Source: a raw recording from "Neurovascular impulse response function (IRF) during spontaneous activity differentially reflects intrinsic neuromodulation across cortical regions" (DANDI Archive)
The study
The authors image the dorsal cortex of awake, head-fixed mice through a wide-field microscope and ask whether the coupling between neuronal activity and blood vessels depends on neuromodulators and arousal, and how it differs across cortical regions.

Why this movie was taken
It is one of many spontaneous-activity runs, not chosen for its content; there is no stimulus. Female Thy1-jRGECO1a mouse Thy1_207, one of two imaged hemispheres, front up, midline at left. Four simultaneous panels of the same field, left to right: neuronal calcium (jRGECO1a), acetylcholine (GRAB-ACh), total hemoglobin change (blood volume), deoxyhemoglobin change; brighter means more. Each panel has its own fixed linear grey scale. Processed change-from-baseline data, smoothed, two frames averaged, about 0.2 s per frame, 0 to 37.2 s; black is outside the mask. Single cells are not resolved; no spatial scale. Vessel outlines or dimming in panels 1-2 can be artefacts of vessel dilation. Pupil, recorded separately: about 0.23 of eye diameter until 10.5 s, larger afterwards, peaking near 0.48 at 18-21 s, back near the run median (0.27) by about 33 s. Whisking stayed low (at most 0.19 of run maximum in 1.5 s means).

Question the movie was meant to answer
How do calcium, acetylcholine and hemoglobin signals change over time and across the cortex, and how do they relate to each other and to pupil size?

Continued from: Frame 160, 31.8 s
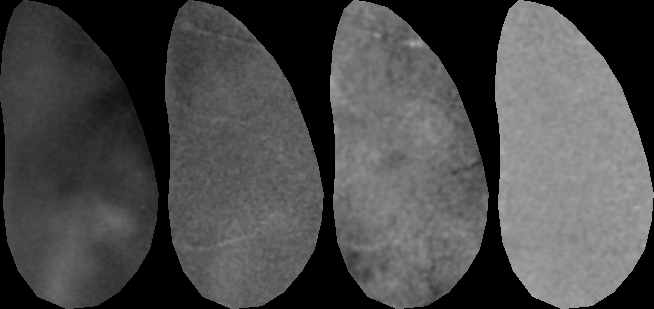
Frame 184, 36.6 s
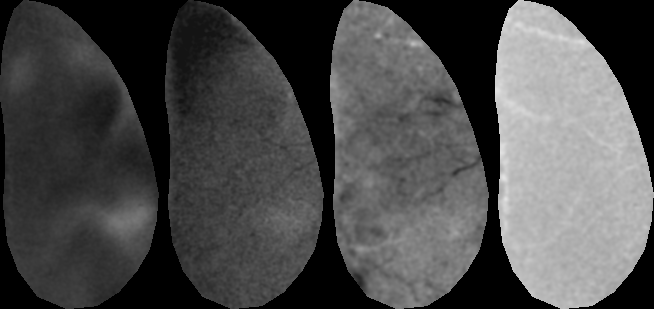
With the pupil back near its median, the cortex settles into a low-arousal pattern, but acetylcholine still pulses. GRAB-ACh signal jumps frontomedially at 32.6 s, when high deoxyhemoglobin should darken it, so release is likely, and again about as strongly at 34.8 s; each pulse is gone within half a second and comes with a broad calcium rise. Between pulses lateral neurons burst at 32.4, 34.2 and 36.0 s, posterior neurons at 32.0–32.4 s and posterolateral neurons at 36.4–36.6 s, probably somatosensory, visual and higher visual or auditory areas. These bursts coincide with low frontomedial GRAB-ACh that the nearly even deoxyhemoglobin cannot explain, partly restoring the link I weakened at 30.6 s, as a tendency. A faint GRAB-ACh brightening at the last burst may be bleed-through or weak release.

Posterolateral tissue gains slightly more volume than elsewhere from 32.8 s, about 1 s after posterior firing, and the posterior branching vein fills by 33.4 s and loses its deoxyhemoglobin excess by 33.8 s, as local coupling predicts, although volume rises hemisphere-wide. Volume recovers broadly again at 35.0–35.8 s. At 36.6 s branching lateral vessels lose volume as deoxyhemoglobin climbs everywhere, suggesting narrowing within another hemisphere-wide swing; dilation to the new burst is not yet due.

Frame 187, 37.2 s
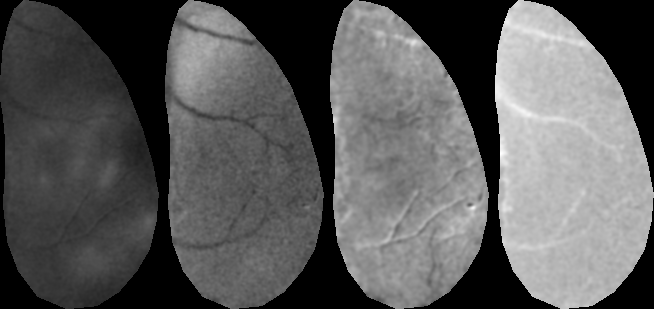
Acetylcholine surges in frontomedial cortex just as the posterolateral burst ends, the abrupt transition this cortex has made repeatedly. At 36.8 s the patch dissolves into a moderate calcium rise across the whole hemisphere, strongest posteriorly, and the frontal GRAB-ACh deficit vanishes in the same frame. By 37.0 s the posterior neurons are quiet, and GRAB-ACh signal has climbed steeply and stays high frontally at 37.2 s while easing elsewhere. Deoxyhemoglobin remains high and rises in the veins, which should darken the map, so release is likely. Firing contracts to small mid-hemisphere patches, probably somatosensory, supporting a shift out of patchy firing as a tendency.

Total hemoglobin dips at 36.8 s, then rises broadly by 37.2 s without a tissue deoxyhemoglobin fall, so oxygenated blood is entering. Early dilation may contribute posterolaterally, but the breadth and its timing after an acetylcholine pulse fit the hemisphere-wide swing seen before, and edged vessels show some movement. Recording ends before any washout. Across the run, local coupling is real but intermittent, and frontal acetylcholine pulses occur at both large and near-median pupil sizes.

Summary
Excitatory neurons fire in shifting patches, acetylcholine comes in brief frontomedial pulses, and vessels often answer firing about a second later, first with arterial filling and then with oxygen-rich venous outflow. At small pupil, firing was brief and patchy (1.4, 3.2 s), with short acetylcholine pulses (1.0, 2.8, 4.6 s). At 9.0 s frontal acetylcholine and hemisphere-wide blood volume rose; medial mid-hemisphere neurons burst at 9.6–10.2 s, before recorded pupil dilation. Blood volume rose locally from 10.4 s, peaked at about 11.8 s and remained raised at 13.6 s, while frontolateral volume was low. After a slight pupil dip, the order repeated (acetylcholine 15.4 s, burst from 16.4 s) as the pupil widened to its peak; bursts then saturated the calcium display (17.2–18.6, 19.8 s), and medial, then anterolateral volume rose. As the pupil shrank, activity moved to frontolateral and lateral cortex; probable looping pial arteries filled about 1 s after the 28.6 s burst (29.6 s), and veins washed out by 30.2 s. Fast hemisphere-wide hemoglobin swings overlay these responses. Frontomedial acetylcholine pulses continued to 37.2 s, when the pupil was near its median.

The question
Partly answered. Frontomedial acetylcholine and hemisphere-mean calcium rose together (correlation 0.84). Regional calcium led regional blood volume by about 1.2–1.4 s medially and frontolaterally (correlations 0.80 and 0.73), with first filling after 0.8–1.0 s and venous washout after 1.6–2.8 s; the match was weak laterally and absent at the posterior pole. Coupling was intermittent: the 12.4 s burst gave no clear second rise, and frontal volume fell at 17–20 s although frontal calcium was raised. Three arousal episodes shared an order: acetylcholine and volume first (9.0, 15.4, 25.2 s), strongest calcium 0.6–1.4 s later, then larger pupil bins (from 10.5, 16.5 and 25.5 s). Acetylcholine also pulsed near median pupil (32.6, 34.8, 37.0 s). Three dilations in one clip cannot separate pupil from time, nor can residual hemoglobin absorption, movement and systemic swings be excluded.

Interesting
1. Patchy firing outside the medial core was strongest when frontomedial acetylcholine was low (correlation −0.39 among low-acetylcholine frames), and acetylcholine often jumped as patches ended (15.0–15.8, 25.0–25.4, 36.6–37.0 s). Acetylcholine may switch the cortex out of patchy synchrony. Low to moderate confidence, since 30.6 s breaks the pattern. Test by event-triggered averaging across runs, a mutant non-binding sensor as control, and optogenetic silencing or activation of basal forebrain axons.

2. Frontolateral blood volume fell while medial cortex filled (11.2, 13.6, 18.0–20.4 s), even though frontal calcium was above baseline in the last episode. Noradrenergic constriction or diversion of blood could explain it; weaker firing than elsewhere may contribute. The pattern is clear, the cause uncertain. Test with a noradrenaline sensor, local adrenergic blockade and arteriole-diameter imaging.

3. The hemisphere-wide swings look like changes in blood flow timed to acetylcholine. Volume led an opposite deoxyhemoglobin change by 0.4 s (correlation −0.88). After frontomedial pulses, volume rose about 0.6 µM on average within 0.6 s and deoxyhemoglobin fell about 1.7 µM within 1 s. Another run of this mouse and a run of a second mouse show the same lag and order, more weakly. Basal forebrain stimulation raises cortical flow with a peak near 1.6 s (PMC3681769), so direct cholinergic dilation is possible, but a common arousal drive on blood pressure, breathing or movement fits the speed at least as well. Moderately confident of the timing, not the cause. Test by recording respiration, arterial pressure and body movement, with muscarinic blockade and optogenetic cholinergic stimulation.

